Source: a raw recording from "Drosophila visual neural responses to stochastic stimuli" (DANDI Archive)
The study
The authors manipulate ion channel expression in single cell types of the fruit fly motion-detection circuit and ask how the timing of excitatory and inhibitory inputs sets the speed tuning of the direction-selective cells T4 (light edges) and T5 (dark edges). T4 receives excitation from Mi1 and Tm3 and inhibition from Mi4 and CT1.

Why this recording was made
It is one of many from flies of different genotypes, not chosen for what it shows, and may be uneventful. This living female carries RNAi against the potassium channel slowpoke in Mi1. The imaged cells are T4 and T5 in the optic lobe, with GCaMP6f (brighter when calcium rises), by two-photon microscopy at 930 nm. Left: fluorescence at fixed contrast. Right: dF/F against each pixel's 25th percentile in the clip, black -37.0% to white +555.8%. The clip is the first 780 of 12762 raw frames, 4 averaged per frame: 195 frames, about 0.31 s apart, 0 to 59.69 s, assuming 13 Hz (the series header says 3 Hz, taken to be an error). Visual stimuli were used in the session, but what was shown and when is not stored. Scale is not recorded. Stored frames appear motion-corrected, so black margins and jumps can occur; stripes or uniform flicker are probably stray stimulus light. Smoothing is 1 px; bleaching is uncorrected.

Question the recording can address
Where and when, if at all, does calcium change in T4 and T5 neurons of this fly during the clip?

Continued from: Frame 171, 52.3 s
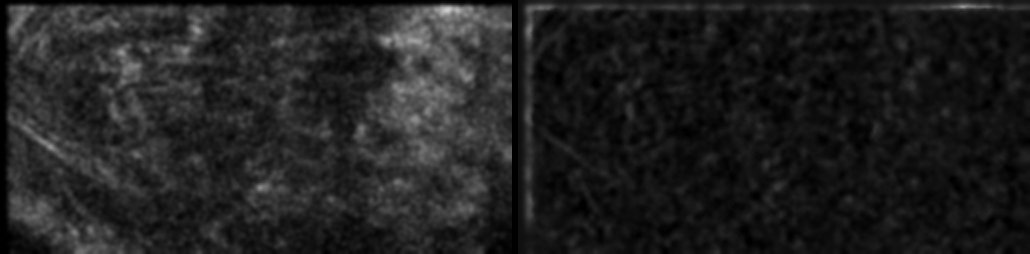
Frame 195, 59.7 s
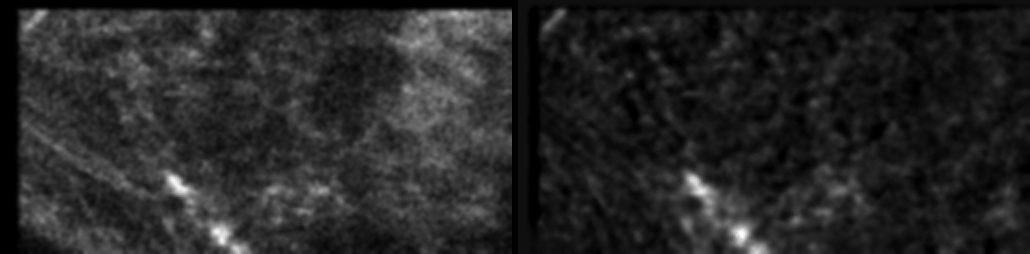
The T4 and T5 neurons repeat the start of the first episode just as the clip ends. After a quiet spell, the neuropil across the fibre tract and the corner fibres rise by more than half from about 56.6 to 57.8 s, as the uniform background begins to climb. Faint spots then appear at the imaged edge near the tract end at 58.5 to 58.8 s, saturate by 59.4 s, and extend along the tract by 59.7 s with a fainter patch deeper inside. The arrangement closely matches 11.4 s, about 48 s earlier, down to the same line of swellings, so the same cells are probably answering the same stimulus again.

The background has switched direction about every 12 s: rising from about 8.6, falling from 20, rising from 32, falling from 44 and rising from 56.5 s. One travelling episode follows each switch. This suits a repeating cycle of light and dark edges moving in two opposite directions, with T4 answering the light edges and T5 the dark ones, but the stimulus itself is not recorded. Movement does not explain so exact a repeat. The broad neuropil stays quiet, and one fly cannot show any slowpoke effect.

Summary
T4 and T5 neurons compute the direction of moving edges. T4 compares excitation from Mi1 and Tm3 with offset inhibition from Mi4 and CT1, and GCaMP6f reports the resulting calcium. Here most labelled neuropil stayed near baseline, while a limited set of neurites lit up in brief waves. The first (10.2 to 13.5 s) and second (23.1 to about 26 s) started at the edge of the imaged region near the tract end and passed to neighbours farther away. The third (33.2 to about 36.3 s) and a weaker fourth (45.8 to about 48 s) crossed in the opposite direction. A fifth, from about 58.5 s, repeated the start of the first in the same neurites about 48 s later. Neurites behind each front dimmed in place, at a rate GCaMP6f can follow, as others brightened ahead, probably because neighbouring retinotopic columns were driven in turn. A slower local event occurred from 36.6 to 39.5 s. Tissue movement accompanied many onsets but was far smaller than the travel, and quiet neuropil largely kept its pattern during the waves. The row of spots at 0.0 s is not secure activity.

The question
Yes, calcium changed. It rose in neurites beside and beyond the fibre tract and in a second patch deeper in the neuropil, in the five waves above. It also rose across the tract and in the far corner at about 9, 33 and 57 s, and in the tract strands at 23.7 and 47.4 s. The bright neuropil beyond the dark gap responded only locally, at 12.9, 33.8 and 37 to 39 s. A visual stimulus very probably drove the waves. The uniform background, probably stray display light, changed about every 12 s with one wave after each change, and a control fly and another knockdown fly in the dataset show waves at nearly the same clip times and in the same directions. The movie cannot show the stimulus itself, identify T4 and T5 directly or test slowpoke knockdown.

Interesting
First, waves came in two kinds. The first, third and fifth went with rising background, the second and fourth with falling background. Neuropil across the tract rose only with the first kind, and the tract strands strongly only with the second. T4 dendrites answering light edges and T5 axons answering dark ones would explain this. I am fairly sure of the pattern and moderately sure of the cause. Logged edges with T4- and T5-specific drivers would test it.

Second, the direction of travel reversed between the first and second pairs of waves, at a similar speed in the three strong ones. Edges moving in two opposite directions, recruiting differently tuned subtypes, are the likeliest cause. I am sure of the reversal and fairly confident of the cause. Subtype-specific labelling would show whether different cells respond.

Third, two separated patches advanced in step within each wave. They could be different compartments of the same cells, or two retinotopic arrays seeing one edge. I am sure of the pattern but cannot choose. Volumetric imaging with a calcium-insensitive red marker and layer markers would separate these possibilities.

